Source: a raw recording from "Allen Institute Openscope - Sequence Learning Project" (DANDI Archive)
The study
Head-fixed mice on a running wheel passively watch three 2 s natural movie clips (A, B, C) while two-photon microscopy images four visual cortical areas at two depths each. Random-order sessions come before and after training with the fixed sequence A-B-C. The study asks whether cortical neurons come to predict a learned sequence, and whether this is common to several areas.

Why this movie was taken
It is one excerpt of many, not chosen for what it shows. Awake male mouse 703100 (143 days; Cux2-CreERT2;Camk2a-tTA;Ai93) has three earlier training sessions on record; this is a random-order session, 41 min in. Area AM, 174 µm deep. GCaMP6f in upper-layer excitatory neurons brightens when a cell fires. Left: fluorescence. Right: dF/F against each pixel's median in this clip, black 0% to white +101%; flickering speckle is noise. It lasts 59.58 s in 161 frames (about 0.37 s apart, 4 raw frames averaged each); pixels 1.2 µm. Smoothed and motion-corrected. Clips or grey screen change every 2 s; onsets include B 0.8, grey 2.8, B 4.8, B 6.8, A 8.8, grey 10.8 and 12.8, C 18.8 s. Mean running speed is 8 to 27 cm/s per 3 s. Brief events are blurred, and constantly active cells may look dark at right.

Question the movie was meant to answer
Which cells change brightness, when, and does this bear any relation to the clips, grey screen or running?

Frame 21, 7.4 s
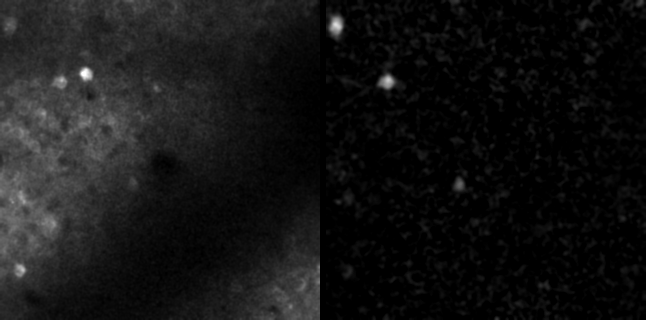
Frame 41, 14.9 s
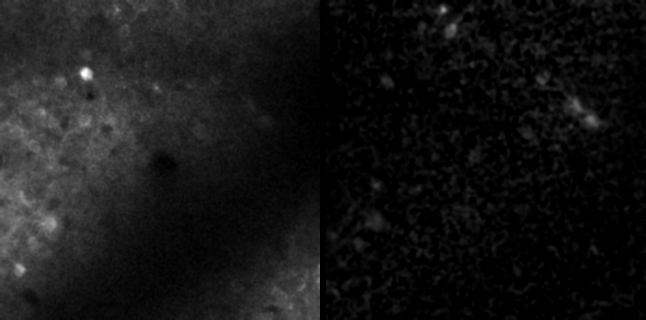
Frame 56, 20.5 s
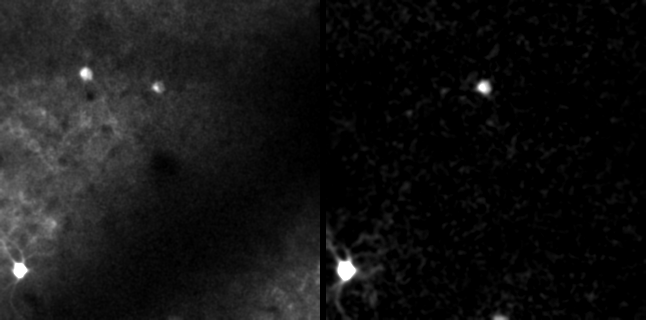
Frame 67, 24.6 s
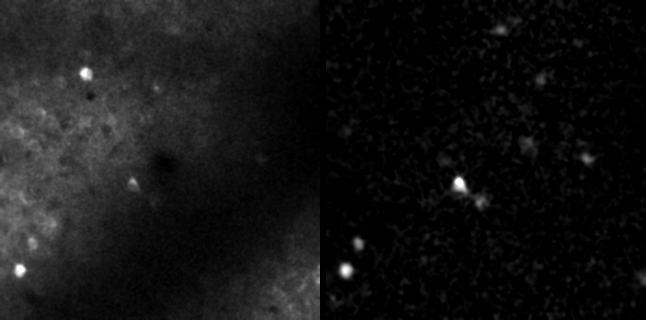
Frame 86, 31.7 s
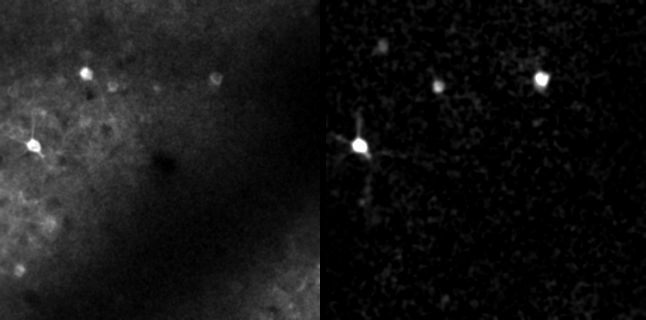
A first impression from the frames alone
Two neurons mark the clip-to-grey change, whatever clip came before. The outer-edge soma is bright 0.6 s into grey at 3.4 s and 0.4 s into grey at 27.2 s. The notes place it at 11.2 to 11.5 s and, weakly, probably at 47.3 s. That covers all four clip-to-grey changes, after B, A, A and C. The cell by the dark spot joins at 3.4, 11.9 and 47.7 s, possibly a little later. Neither is reported at the grey-to-grey boundaries at 12.8 and 28.8 s. Inference: these are offset or contrast-decrement cells, a complement to the B cells that fire at the step from grey. The notes mention these events one at a time but do not count them as a rule.

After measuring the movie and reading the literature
A few spots fire when movie becomes grey
In visual area AM of a mouse watching short movies, one small spot lit up at only two of four changes from a clip to a grey screen and one dim cell at all four (two weakly) but also during the grey itself, so the claimed pair of cells that mark every such change does not hold up, although a neuron in a second area did so at all five of its changes.

The claim was that two AM neurons mark the change from movie to grey, whichever clip came before. The tests that would settle it, averaging the whole session and comparing luminance and contrast steps, cannot be run here. Those that could be run go partly against it.

The outer-edge spot responds at 2 of 4 changes: +79% after B, +47% after one A, and nothing after the other A or after C. The extra events credited to it belong to two other cells. It is nonetheless selective: 0 of 18 clip-to-clip changes, 0 of 5 grey-to-clip, 0 of 2 grey-to-grey. At about 5 um across, against 12-14.5 um for four somata, it may be a dendrite or the cap of a soma.

The cell beside the dark spot responds at 4 of 4, two weakly, but also around 2 of 2 grey-to-grey boundaries and at 1 of 18 clip-to-clip changes. It prefers grey rather than marking the change. A left-edge soma the reader missed responds at 3 of 4, but also at two clip-to-clip changes.

None of the three survives correction over 129 sites. The field holds five offset-like sites where one is expected, p about 0.03, yet the population response is not raised.

The strongest case is elsewhere. One LM cell of the same mouse fires at 5 of 5 clip-to-grey changes, after A or B, at 0 of 24 other boundaries, and at no other time. It survives correction in its movie (0.002) and over all 917 sites (about 0.008). C-to-grey never occurs there. Of four further movies, it is the only one with such a cell; the AM pair did not repeat ten days earlier, and two other mice show no excess, although the method found little stimulus locking there either.

Processing: each frame averages four raw frames, so order within 0.37 s is unresolved, and the change itself falls inside some frames. Averaging, smoothing or the display baseline cannot create rises in one spot alone, and traces came from the fluorescence panel. In-plane motion is at most 0.15 px; axial motion is untested. The 60 s excerpt is the main weakness: with four changes, an apparent rule can arise by selection.

Seen: timing at these boundaries. Inferred: offset or grey preference. Untested: contrast decrement, independence of the clip, learning. Layer 2/3 V1 cells active about 300 ms after grey onset are already in print (PMC10849505), as are image-unspecific stimulus-off cells across visual areas (PMC12094227). Only the areas and natural-movie setting are left as new. The record does not mention the effect, and no source paper was found.

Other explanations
1. Chance: sparse firing picked from 129 ROIs. For: corrected p 0.08 to >1; ROI counts in the four other movies are not significant (2, 3, 1, 0 against null medians 1, 2, 1, 2; perm p 0.20, 0.35, 0.77, 1.0). Against: large events (z 15-26) confined to grey at the outer-edge spot, and the LM cell. About 30% for the AM pair.
2. Response to the end of a clip whatever follows. Tested: outer-edge spot 0 of 18, spot cell 1 of 18, left-edge soma 2 of 18, LM cell 0 of 16 clip-to-clip. Rejected as a general account here, though two other LM cells (y107 x274, y290 x148) do respond after B whatever follows. <7%.
3. Local receptive-field step (a given part of the last frame giving way to grey) rather than a full-field offset. Cannot be separated without clip pixels and gaze; it would explain failures between repeats only if gaze moved. About 45% as mechanism.
4. Running: at the four AM changes 18, 23, 21, 27 cm/s; the outer-edge spot's successes (18, 21) and failures (23, 27) differ little; 3 s bins are coarse. Pupil not available. About 10%.
5. Artefact: in-plane motion and saturation measured and not supported; axial motion not measurable, but it would not brighten different spots at different changes. <5%.
6. Learned expectation: no control; the present order is random and nothing requires learning. <5%.

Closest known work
Nearest: PMC10849505 (opened, passages). Same: two-photon imaging of mouse layer 2/3 in a visual sequence paradigm; counts grey-responsive cells and reports a subpopulation active about 300 ms after grey onset plus one ramping late in grey; grey-period temporal structure largely unchanged by training. Differs: V1, gratings, 800 ms grey after a fixed or variant sequence. Left as new: only the area (AM, LM) and natural-movie clips in random order.
PMC12094227 (opened, passages). Same: stimulus-off clusters in visual cortex raised in the grey interval, not image-specific, in all visual areas and commoner in higher areas than V1; some stimulus-on cells add a small offset response. Differs: Neuropixels spikes, flashed images, task.
PMC13585280 (opened, passages): covers AM and LM; the passages seen do not describe offset to grey.
PMC9072422 (abstract only): ON and OFF luminance domains in mouse V1; mechanism precedent only.

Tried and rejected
- Same AM field 10 days earlier (registration correlation 0.70 at +22,-12 px). At the outer-edge position the trace peaks at 2.5 and 6.7 s and near 24.4-24.8 s, around the ends of A clips, one of them followed by another clip; the spot position is noise in shadow. Cell identity not established. The left-edge soma is out of that field.
- The earlier session's candidate (y104 x49; 4 of 7, corrected p 0.07) also rises at C-to-B, and its match here (y82 x61) fires at grey-to-grey and clip-to-clip changes too.
- A second LM candidate (y66 x248; 4 of 5) also responds at four clip-to-clip changes; corrected p 0.14.
- A dim site (y56 x288) resembling the spot cell (r 0.57) has baseline 8 of 255; not trusted.
- A dendrite at upper right (y9 x263) rises after two A-to-grey changes and also in the second grey, 29.4 s.
- Population mean at clip-to-grey is not raised: 0.21 z against 0.29-0.40 elsewhere.
- Positive control: the same test finds 9 ROIs (grey-to-clip) and 10 (clip A), both p 0.001, in AM, and 17 and 30 in LM. It found no excess for clip A or grey-to-clip in the other two mice, so their negatives are weak.
- Not possible: luminance or contrast steps, gaze, pupil, whole-session averages.
- First local registration failed for the left-edge cell and was rerun without it.

